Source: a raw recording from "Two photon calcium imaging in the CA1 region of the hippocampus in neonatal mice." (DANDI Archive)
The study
Hippocampal area CA1 was imaged by two-photon microscopy in unanaesthetised, head-fixed mouse pups aged 5 to 12 days, in most sessions while their spontaneous movements were recorded. The collection was made to relate the activity of CA1 pyramidal cells and inhibitory interneurons to the pup's own movements, and to ask whether this changes with age.

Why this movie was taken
It samples spontaneous activity of inhibitory axons in the CA1 pyramidal cell layer of a postnatal day 9 GAD-Cre pup. Axon-targeted GCaMP6s (Cre-dependent AAV9, injected into the ventricle at P0) is expressed in GABAergic neurons; brightening reports calcium rises in their active axons. One grey panel, a single imaging plane; scale not recorded. The clip covers 0 to 59.53 s in 152 frames, about 0.39 s apart, each averaging two raw frames (acquired at about 5.1 Hz), so faster changes are blurred. No stimulus was given. Recorded movements: complex movements at 1.6-4.0 and 7.7-13.8 s, a startle at 43.6 s, a twitch at 54.0 s. The authors corrected motion, but body movements can still shift the focal plane; bleaching is uncorrected. Lightly smoothed, edges trimmed, fixed contrast, enlarged 2x; possibly rotated or mirrored.

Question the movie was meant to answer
Does calcium in inhibitory axons change over the minute, where, and is there any relation to the pup's movements?

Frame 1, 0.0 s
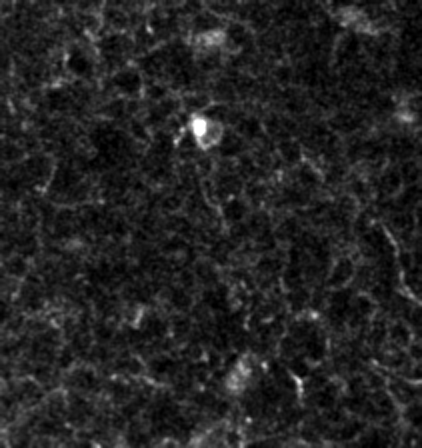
GABAergic interneurons in this nine-day-old pup's CA1 send axons among the pyramidal cell bodies, where basket-type cells form synapses around the soma and so control whether and when pyramidal cells fire. Spikes invading these axons open calcium channels at the boutons; calcium triggers GABA release and also brightens the axon-targeted GCaMP6s. In other work, mouse CA1 becomes most prone to network bursts in the second postnatal week, after synaptic inhibition has become effective [PMC9762703]. In neonatal rats, startles and twitches are often followed by hippocampal sharp waves, probably through sensory feedback [PMC10217913]. The recording therefore asks whether these axons become active spontaneously, and whether that activity follows movement.

At the start, before the first recorded movement at 1.6 s, thin, beaded axon segments carry modest signal and curve around dark, rounded gaps that are probably unlabelled pyramidal somata. A few longer stretches of neurite stand out, but one frame cannot separate active calcium from high indicator content or a favourable position in the plane, so it does not show whether the axons are resting. The ring-shaped cell in the upper half is probably an interneuron soma that retains some indicator around its nucleus; the intense body against it could be a second cell or an indicator aggregate. Its brightness alone does not show firing.

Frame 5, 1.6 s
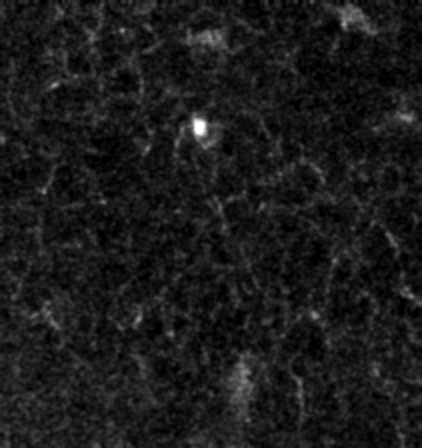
The inhibitory axons dim together before the pup moves. Their shared signal falls by about 13% over the first 1.2 s, in every part of the field, while the ring-shaped soma and the other interneurons keep nearly the same optical section. Calcium clearing from axons that had fired just before the clip would do this; an earlier burst is a guess, since it was not recorded. A varicosity to the right, above the level of the lower interneuron, loses signal over the same time. No axon brightens and stays bright, so there is no sign of a burst leading into the movement.

At 1.6 s, as the first complex movement begins, the tissue has probably shifted through the focal plane. The ring-shaped soma loses part of its outline, the broad cell body near the bottom becomes elongated and smeared, and several neurites around it vanish while others, such as the curved process beside it, show a different stretch. GCaMP6s usually decays too slowly to erase an axon within one 0.4 s step, and falling calcium would not change its shape. The added loss at 1.6 s therefore cannot be read as movement silencing the interneurons. Any axonal response is best judged once the same segments return to focus.

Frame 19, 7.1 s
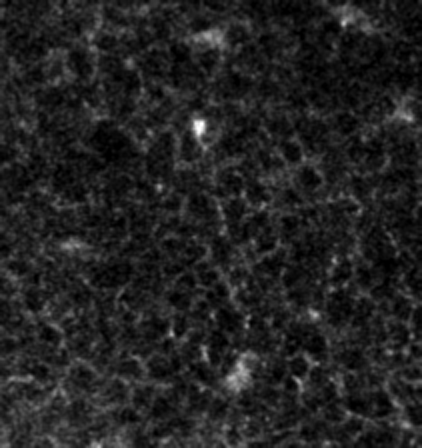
The axons give no clear calcium response to the first movement, but a weak, widespread rise may be starting before the second. While the pup moves, different neurites come into view: by 2.4 s the ring-shaped soma has its outline back, and at 3.5 s a long curved process appears beside the lower cell body, then breaks up by 4.3 s. Such brief exposure of whole stretches fits tissue passing through the focal plane better than axonal firing. At 4.3 and 5.1 s, with the movement over, the fine axons are still dim.

By 6.3 to 7.1 s, a mesh of beaded segments outlines many dark, probably pyramidal, somata, most clearly in the lower half. Shared calcium entry into perisomatic boutons could produce this, as when several basket-type interneurons fire together. But the ring-shaped soma fades again and a blurred patch appears at left, so the plane has probably drifted too. The mesh emerges over 2 s after movement ended, before the next at 7.7 s, so a link to either is unproven.

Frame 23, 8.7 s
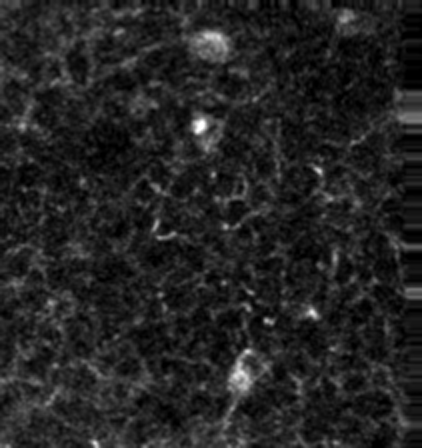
Inhibitory axons reach a shared peak just as the pup's second complex movement begins at 7.7 s, but the rise comes before it. Their signal, about 40% above its level at 4.7 s, has climbed through every part of the field by 7.5 s and holds at 7.9 s. The three best-seen somata change little between 6.7 and 7.5 s, so shared calcium entry probably contributes, and movement did not start it.

Single axons join in. A swelling beside a dark, probably pyramidal, soma on the right, above the level of the lower interneuron, nearly triples between 6.7 and 7.5 s, and a segment at the lower left edge more than doubles at the same time. Both suit boutons loaded with calcium by a short burst of spikes. Their sudden drop at 8.3 s is too fast for GCaMP6s, but the tissue also jumps then, so it shows displacement and not silence.

By 8.7 s movement has carried a different level of tissue into the plane: the lower cell shows a rim of cytoplasm around a dark centre, probably its nucleus, plus an emerging process, while the uppermost soma becomes a broad disc. Both fit new optical sections through interneurons, not firing.

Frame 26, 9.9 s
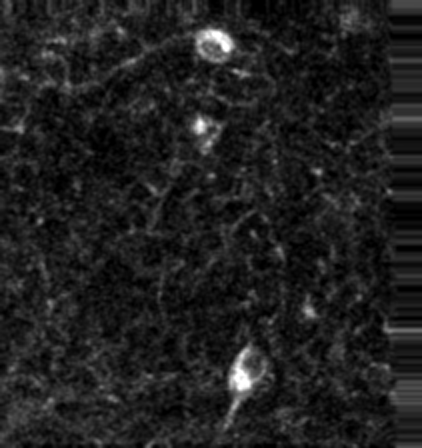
The two best-resolved interneurons are probably being sectioned nearer their middles as the second movement continues, and no axonal calcium response can be separated from that shift. The uppermost soma changes steadily from a filled disc at 8.7 s to a ring of indicator around a dark nucleus at 9.9 s, and its long, gently curving process joins the cell body. The lower cell shows a sharper nuclear outline and a stronger process at its base. Firing could brighten cytoplasm, and a somatic calcium rise is not excluded, but it would not by itself uncover a nucleus.

The perisomatic axons do not follow the somata. Many short segments seen at 8.7 and 9.1 s are lost by 9.9 s, and a long, faint neurite above the lower cell is clear only at 9.5 s. Loss within 0.4 s is quick for GCaMP6s, so these axons have more likely left the plane than fallen silent.

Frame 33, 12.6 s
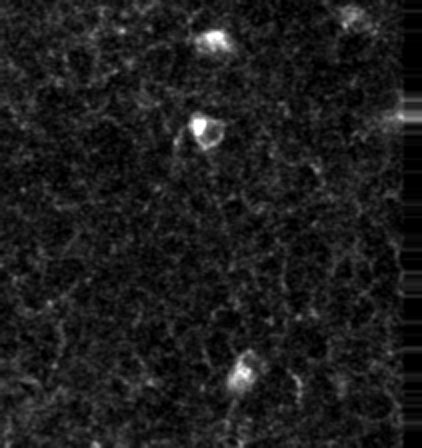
The pup is still moving, and the tissue seems to be sliding back toward its earlier depth, with no convincing calcium response in the inhibitory axons. Until 11.0 s the interneurons hold nearly the same optical section. From 11.8 s they change in opposite ways: the uppermost soma goes from a ring to a solid cap and loses its long process by 12.6 s, and the lower cell's nuclear outline and basal process blur, while the soma between them regains the ring and bright attached body seen at the start. A shared calcium rise or fall would not close one nucleus and uncover another, but a depth shift would.

Among the axons, weak, beaded outlines return around dark, probably pyramidal, somata. A short curved segment beside the lower cell appears by 11.8 s and persists to 12.6 s. Sustained calcium in that axon is possible, but its arrival with the new plane makes re-exposure likelier. Movement has therefore not visibly recruited these axons, though a weak response could be hidden.

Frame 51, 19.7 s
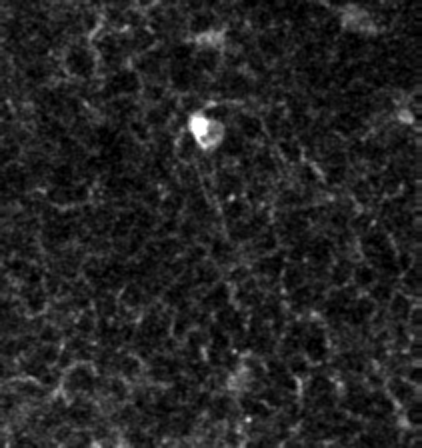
The pup stops moving at 13.8 s, and the inhibitory axons show no burst locked to that moment. One bouton does brighten soon after. A small varicosity below and to the right of the ring-shaped soma more than doubles within one 0.4 s step at 15.4 s, about 1.6 s after movement ended, stays in place, and fades back by 17.3 s. That fast rise and slower fall suit GCaMP6s reporting a short burst in one axon; a single event cannot tie it to the movement.

The tissue meanwhile settles to another depth: the uppermost and lower interneurons fade over about 5 s, while the ring-shaped cell stays bright and gains a curved process by 17.3 s, longer at 19.7 s. A bent axon segment left of centre strengthens from 16.2 to 18.5 s, then weakens, as one firing axon might, though drift could expose it too.

Between 18.5 and 19.7 s, beaded outlines brighten around many dark, probably pyramidal, somata, and the shared signal rises by about a quarter while the ring-shaped soma keeps its section. Shared perisomatic calcium entry is now plausible, with drift adding to it. At nearly 6 s after movement, a direct response is doubtful.

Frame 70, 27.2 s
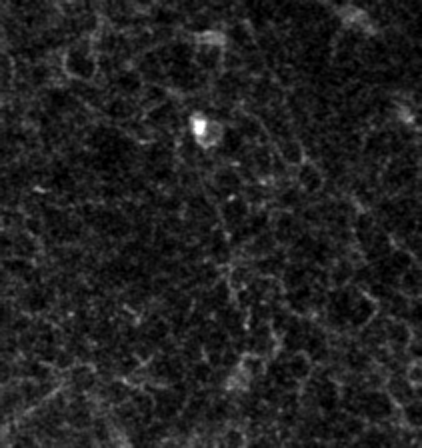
With the pup at rest, the inhibitory axons pass through two shared rises. Their signal keeps climbing to a first peak at 20.5 s, about 40% above its level at 18.5 s, dips at 22.1 s, peaks again at 22.9 s, then declines until 26.0 s. The ring-shaped soma holds nearly the same section through both peaks and the dip between them, so synchronous interneuron firing, loading many boutons with calcium, probably contributes. No movement is recorded near either.

Two boutons behave as single firing axons would. The varicosity on the right, above the level of the lower interneuron, which flashed at 7.5 s, brightens again from 20.1 to 21.3 s. The one below the ring-shaped soma that flashed at 15.4 s is weak at 21.7 s, peaks at 23.3 s and fades over the next second or two. Their different timing shows that the shared rises are not one uniform change of the whole picture.

Drift continues as well: the ring-shaped soma loses much of its rim by 24.8 s and regains it by 26.0 s, perhaps through breathing, and the forked axon to its right traces slightly different outlines by 27.2 s. The appearance of any one segment therefore remains uncertain.

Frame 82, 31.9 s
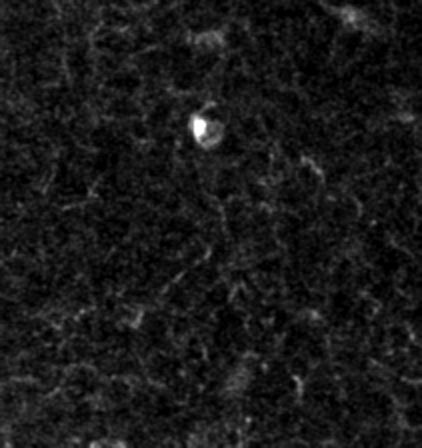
Inhibitory axons now give clear evidence of spontaneous activity, about 14 s after the last recorded movement. A varicosity to the right, above the level of the lower interneuron, is faint at 27.2 s, bright by 28.0 s, holds its maximum from about 28.4 to 29.6 s and is back near baseline by 31.9 s. This fast rise and slower decay is what GCaMP6s would report if a short burst of spikes opened calcium channels there. It is the same site that flashed at 7.5 and 20.5 s, so one axon is probably firing repeatedly, each time as the axons around it brighten.

The forked axon brightens at 28.0 s while keeping its shape, and two small spots below the ring-shaped soma stay in place. Beaded outlines strengthen over much of the field, peak together at 28.4 s and then fade by about 30% until 31.9 s, with a time constant near 2 s. Several interneurons probably fired together.

Drift still contributes. The ring-shaped soma gains rim and a curved process from 28.8 s onward, and a new oblique axon appears by 31.1 s, so part of the later dimming is loss from the plane. Any GABA release remains an inference.

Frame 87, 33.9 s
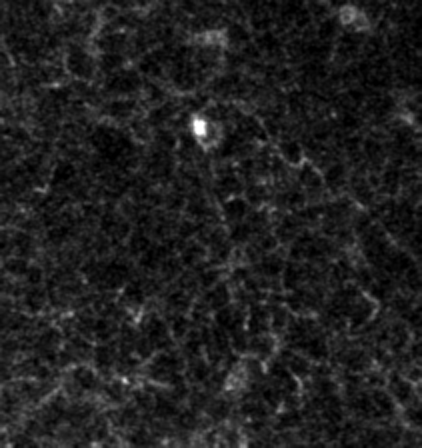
The inhibitory axons again outline many dark, probably pyramidal, somata, with the pup at rest for about 20 s. Their signal rises by about 20% between 31.9 and 33.9 s, and every part of the field takes part, which shared calcium entry would produce. The rise is small and depth is moving too, so the two cannot be separated here. As the outlines strengthen, the ring-shaped soma loses its curved process and much of its rim, the oblique axon fades, and the blurred cell at upper right resolves into a small ring. A long, thin axon also emerges beside the ring-shaped soma from 32.7 s, linking up with the forked axon and continuing beyond it. Calcium entry could light up a whole axon, but would not sharpen one soma while erasing part of another.

A bouton-like spot at lower left, bright at 33.5 and 33.9 s, is a weak candidate for local calcium entry. The varicosity that flashed near 28.4 s stays dim, so whatever lifts the mesh this time does not recruit that axon.

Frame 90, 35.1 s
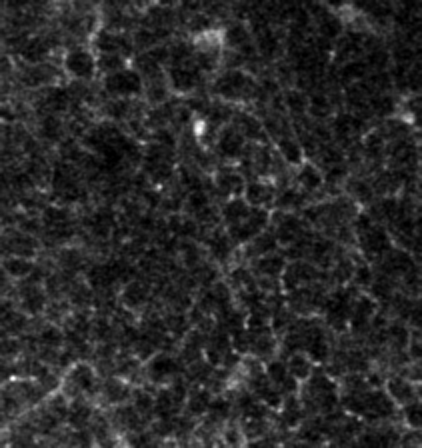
Inhibitory axons across the field brighten together between 34.7 and 35.1 s, about 21 s after the last recorded movement, making this the strongest candidate so far for a shared burst. Until 34.7 s most perisomatic segments are faint; one 0.4 s step later, beaded rims surround many dark, probably pyramidal, somata in both halves of the field, and the haze between them rises too. Near-simultaneous spikes in several basket-type interneurons could do this by admitting calcium at many boutons. In other work, the neonatal hippocampus generates such synchronous events at rest. The forked axon and its thin connecting process keep their course while the mesh appears around them, so the plane has not changed entirely.

Depth has still shifted: the small upper-right ring blurs by 34.3 s, and by 35.1 s the ring-shaped soma has lost most of its rim and its attached body is smaller and dimmer. New bouton-like spots, including one below and left of that soma, may therefore be activity or re-exposure. A gradual decay with unchanged shapes would favour calcium.

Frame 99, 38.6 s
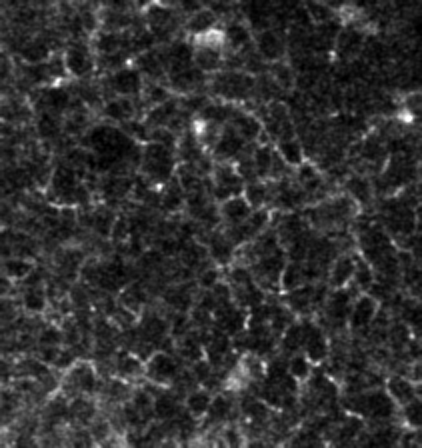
Inhibitory axons fire in what looks like two shared bursts, and by 38.6 s reach their strongest brightening so far, about 25 s after the last movement and 5 s before the recorded startle, so no movement explains it. The rise seen at 35.1 s peaks at 35.5 s, about 40% above 34.3 s, falls by a fifth by 37.1 s, and then climbs by a third to 38.6 s. Every part of the field follows the same course, including the haze between outlines, and the decay lasts over a second, as GCaMP6s would if calcium were clearing from many boutons.

Depth does move during this time: the ring-shaped soma and its attached body strengthen at 37.5 to 37.8 s and partly weaken again. But the axons keep brightening through both the return and the loss of that soma, so rocking between two depths does not explain the rise. The uppermost soma dims and returns with the axons, which could be its own calcium or refocusing. Several lower-right rims and the forked axon are brighter at 38.6 s along nearly the same paths as at 35.1 s, which favours synchronous interneuron firing.

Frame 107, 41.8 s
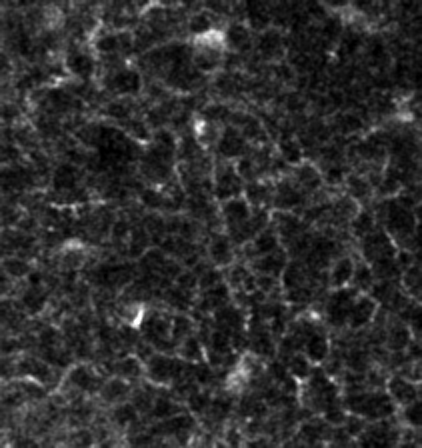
Inhibitory axons reach their strongest shared calcium signal so far at 39.8 s, nearly 4 s before the recorded startle and with no movement under way. From 37.1 s their signal has risen by over 40% in every part of the field, and it is still high at 41.8 s, only about a tenth below the peak. A plateau this long needs repeated spikes in many interneurons, since GCaMP6s decays within a few seconds of a single burst. In other work, mouse CA1 shows strong network bursts in the second postnatal week [PMC9762703]. The attached body of the ring-shaped soma dims around the peak, so the plane has also shifted, but a shift alone would not lift the whole field and its haze together.

One inhibitory process at lower left may add a local rise. One limb of a faint hooked segment strengthens at 40.6 s and is by far the brightest neurite nearby at 41.4 and 41.8 s, while the branched axon below it keeps its path and roughly its brightness. Rounded haze appears beside it, so a new structure may instead be entering the plane. The varicosity on the right that flashed near 28.4 s brightens again from 41.0 s.

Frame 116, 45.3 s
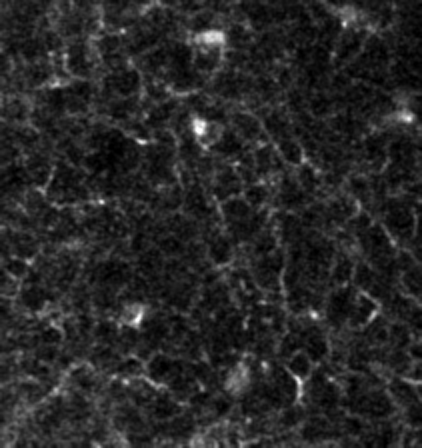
The shared axonal signal peaks once more at 43.4 s, in the frame just before the startle at 43.6 s, and then falls by about a fifth by 45.3 s. The rise therefore precedes the movement, and the startle is followed by decline, not by a shared burst. The interneuron somata keep similar sections across this fall, so calcium clearing is the simpler reading of the thinning mesh.

The varicosity beside a dark, probably pyramidal, soma on the right is the same one that flashed at 7.5, 20.5 and 28.4 s. It began to brighten at about 41.0 s, over 2 s before the startle, holds its maximum from about 42.2 to 44.2 s, and declines to a smaller spot by 45.3 s without moving. This suits GCaMP6s reporting sustained firing of one axon, again joining a shared rise.

The stem of a branched axon below it brightens from 43.4 s to a maximum at 44.5 s, about a second after the startle. That is a possible delayed response, but the stem was already rising and falling before, and its branches change outline. At lower left, the hooked process dims, then sits on the edge of a small rounded profile by 45.3 s, so that rise may have been a structure entering the plane.

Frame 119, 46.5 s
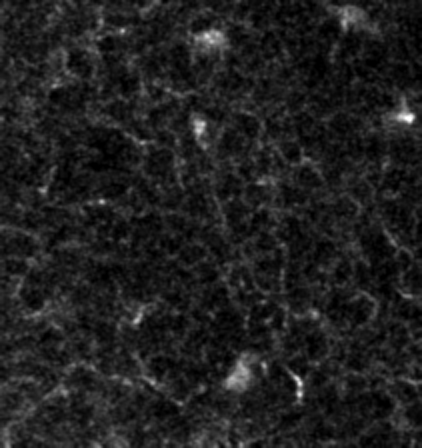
About 2 to 3 s after the startle, the inhibitory axons show no delayed burst and keep growing quieter. Their shared signal falls another 17% between 45.3 and 46.5 s, continuing a smooth decline that began at 43.4 s, just before the startle. The decline has a time constant near 2 to 2.5 s and runs through every part of the field, while the three best-seen somata keep profiles about as similar as in consecutive frames. Calcium clearing from boutons after a shared burst explains this better than a change of depth.

Some drift goes on: the ring-shaped soma loses rim and its attached body dims, while the lower interneuron fills from a mottled profile to a brighter, more solid one. At lower left, the small rounded profile thins away over about 1 s, leaving only the short hooked process; a structure passing through the plane or falling calcium could each do that.

The branched axon below the varicosity loses its branches by 45.7 s, yet its stem stays bright and becomes beaded. Sustained calcium is possible there, but without a clear decay the stem may simply be well labelled and in focus, so a response to the startle remains unproven.

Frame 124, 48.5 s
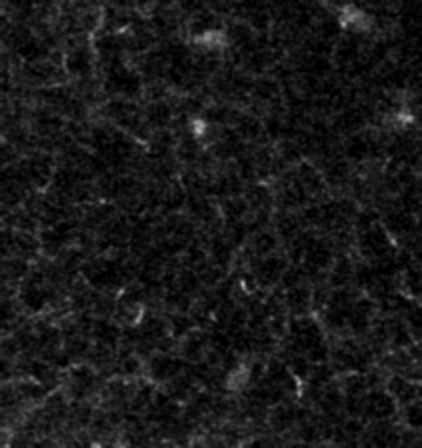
The inhibitory axons fall quiet as the pup rests, with no delayed burst up to 5 s after the startle. Their shared signal drops a further 16% between 46.5 and 48.5 s and is now little more than half its level just before the startle, in every part of the field. The slowing, smooth decline is what calcium clearance after a shared burst would give. The interneuron somata still show similar profiles, although the lower one fades to a small, faint patch and the bright cell at the right edge loses its process, so drift removes some signal too.

Against this dimming, a curved axon segment above the lower interneuron strengthens from a faint spot at 46.9 s to a clear hook by 48.5 s. A local calcium rise is possible. Yet two other small spots to its left sharpen from about 47.3 to 47.7 s, which suggests new pieces of axon coming into focus.

The beaded stem beside the lower interneuron now dims without changing course, to about half its maximum at 44.5 s by 47.7 s. This supplies the missing decay and fits calcium clearing after activity near the startle, but the whole field decays with it, so it is no specific response to movement.

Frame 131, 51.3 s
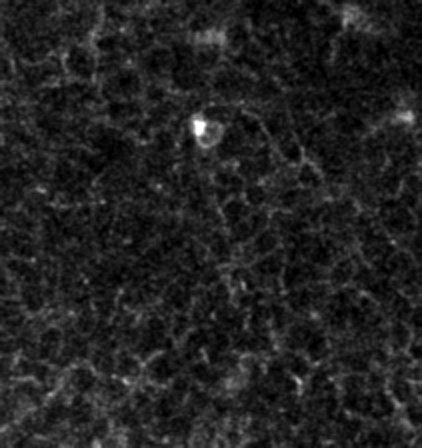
Inhibitory axons begin another shared calcium rise nearly 8 s after the startle and before the twitch at 54.0 s. Their signal reaches its lowest level about 49.3 to 49.7 s, then gains about a quarter between 50.5 and 51.3 s; beaded outlines surround many dark, probably pyramidal, somata, and the forked axon and its long connecting process brighten along unchanged paths. The ring-shaped cell regains its rim between 49.7 and 50.5 s, and then keeps its section while the mesh appears. A field-wide rise past a soma held in the same section makes near-synchronous interneuron firing the likelier cause, though its rim also brightens slightly in the last step, so clearer focus could contribute.

Earlier changes look more like drift: the hook above the lower interneuron alters shape at 48.9 s and is nearly gone by 49.7 s, too soon for a single segment to be judged. The stem beside that cell has stopped fading and holds a steady level, about half its maximum near 44.5 s. That fits a well-labelled axon back at rest after the earlier shared activity, with no new response to the startle.

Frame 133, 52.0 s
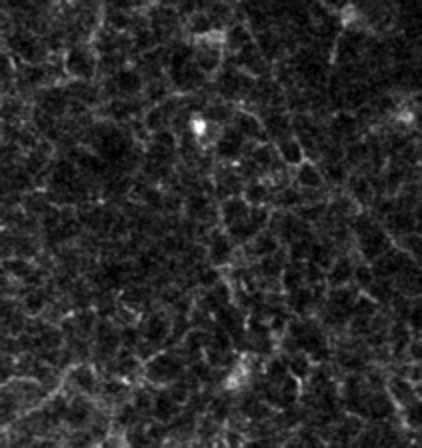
The shared rise in the inhibitory axons continues, 2 s before the recorded twitch: their signal gains a further 20% between 51.3 and 52.0 s and is now nearly half above its level at 50.5 s. Outlines sharpen around many dark, probably pyramidal, somata, and the forked axon and its long process grow brighter along nearly the same course. Calcium entering the boutons of several interneurons at once would build up over 1 to 2 s in this way, as spikes add faster than GCaMP6s decays.

The plane has moved as well. The ring-shaped soma narrows at 51.6 s and loses part of its rim by 52.0 s, while the uppermost interneuron gains a curved process, the upper-right cell shows a clearer one, and the lower interneuron fills from a faint patch to a brighter, elongated body. A long, straight process below the ring-shaped soma is clear only at 51.6 s, too brief for GCaMP6s decay. These changes make the brightness of individual segments unreliable, and the Y-shaped axon and short stem flanking the lower interneuron change little. They do not cancel the field-wide rise, which began before the soma lost its rim.

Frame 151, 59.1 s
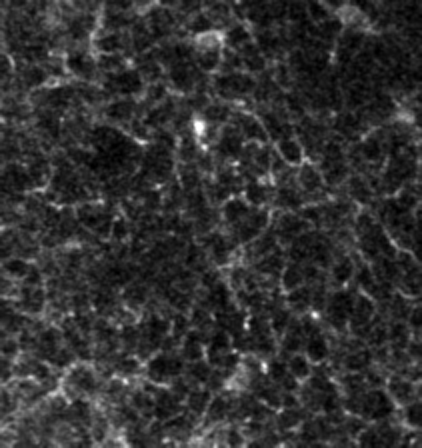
The inhibitory axons stay active around the twitch at 54.0 s without a shared burst locked to it. Their signal peaks at 53.2 s, before the twitch, and is falling when the pup moves. It then fluctuates well above its resting level near 49.5 s, with smaller peaks at 54.8 and 57.2 s, before climbing steeply from 58.0 to 59.1 s. The ring-shaped soma has its full rim at both smaller peaks and the forked axon keeps its course, so this is probably repeated synchronous calcium entry, not alternation between two tissue depths. The bump at 54.8 s, about 0.8 s after the twitch, is no larger than the one at 57.2 s, which has no movement near it.

One bouton is a better candidate for a response. The varicosity below and to the right of the ring-shaped soma jumps between 54.4 and 54.8 s and decays over the next 2 s in place. It had flashed at 15.4 and 23.3 s too, the latter with the pup at rest, so it may equally be spontaneous.

At 58.3 s the varicosity above and right of the lower interneuron more than doubles in one step, its fifth flash at the same site. About 4 s after the twitch, this is probably spontaneous firing.

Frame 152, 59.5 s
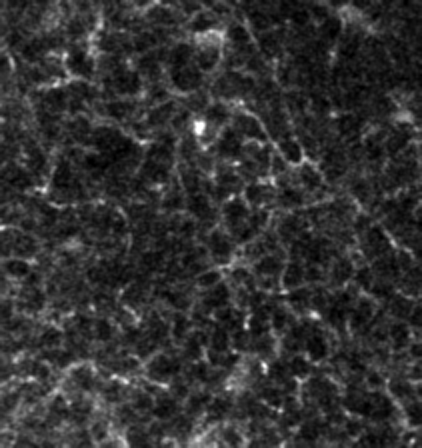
The inhibitory axons hold their shared rise at 59.5 s, with nearly the same outlines around many dark, probably pyramidal, somata. The overall signal gains only about 2% in this last 0.4 s, and the somata and the axon mesh match the previous frame closely, so many boutons probably still carry raised calcium. Small differences remain: a long, thin axon descending toward the forked axon becomes continuous, the process past the ring-shaped soma strengthens, and the branch point below the arching axon at lower left dims while neighbouring beads stay bright. Slight movement of the plane explains these better than calcium would.

The varicosity above and right of the lower interneuron flattens and has lost some of its brightness since 58.3 s, with a faint process beside it. It has flashed and faded at this site several times, so the early decline of a calcium transient is more likely than a structure merely coming into focus.

The clip ends before the shared rise can decay. Over the minute, the axons brighten together repeatedly without a movement to start them, and no axonal response to movement is demonstrated; a weak one could be hidden by focal shifts.

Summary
In CA1, interneuron axons form synapses around pyramidal cell bodies. Spikes open calcium channels at their boutons, driving GABA release and brightening the axonal GCaMP6s. The axons brighten together repeatedly: the clearest peaks are at 7.5, 20.5, 22.9, 28.4, 35.5, 39.8, 43.4, 53.2 and 57.2 s, and another rise is still under way at 59.5 s. The largest plateau, about 38 to 44 s, nearly doubles the field's signal over its quiet levels near 32 and 49.5 s, then decays over about 2 to 2.5 s. These rises probably report near-synchronous firing of many interneurons. During the complex movements (1.6-4.0 and 7.7-13.8 s), somata and neurites changed section without lifting the field. Focal drift also changes which segments are seen at rest. One varicosity flashed in place near 7.5, 20.5, 28.4, 41-45 and 58.3 s, and another near 15.4, 23.3 and 54.8 s, as repeatedly firing single axons would.

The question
Calcium in the inhibitory axons does change, probably both across the whole field and in single boutons. The shared rises follow nearly the same course in every part of the field, including the haze. Depth alone is a poor explanation: from 3.2 to 9.9 s the somata changed section clearly while the field stayed level, whereas from 43.4 to 46.5 s it fell by about a third with soma profiles nearly unchanged. Depth still covaries with brightness, so exact amplitudes are uncertain. The local events lie to the right, above the level of the lower interneuron, and just below the ring-shaped soma.

No response to movement is demonstrated. The rises at 7.5, 43.4 and 53.2 s came before the second complex movement, the startle and the twitch, and most others occurred at rest. The startle was followed by decay. After the twitch came a small shared bump and one bouton flash at 54.8 s, but similar events occurred without movement. One minute with four movements and shifting focus cannot exclude weak responses.

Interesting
Three of the four movements began within about a second after a shared axonal peak. Axonal activity could precede movement, or both could follow a common state such as active sleep. This was noticed afterwards in a handful of events, so confidence is low; aligning many movements across the full recording, split by sleep state, would test it.

The recurrent varicosity joins some shared rises (7.5, 20.5, 28.4, 43.4 and 58.3 s) but stays dim at 35.5 and 39.8 s. Different sets of interneurons may fire in different bursts, though its absence then may partly reflect a shifted plane. Confidence is low to moderate; volumetric imaging with a calcium-independent red label would test it. In other work, CA1 burstiness peaks in the second postnatal week, after inhibition becomes effective [PMC9762703].

Beaded axons already enclose many dark somata, suggesting perisomatic baskets at P9. I am fairly sure of the outlines, but not of synapses or cell type; parvalbumin, CCK and gephyrin staining, or paired recordings, would test this.

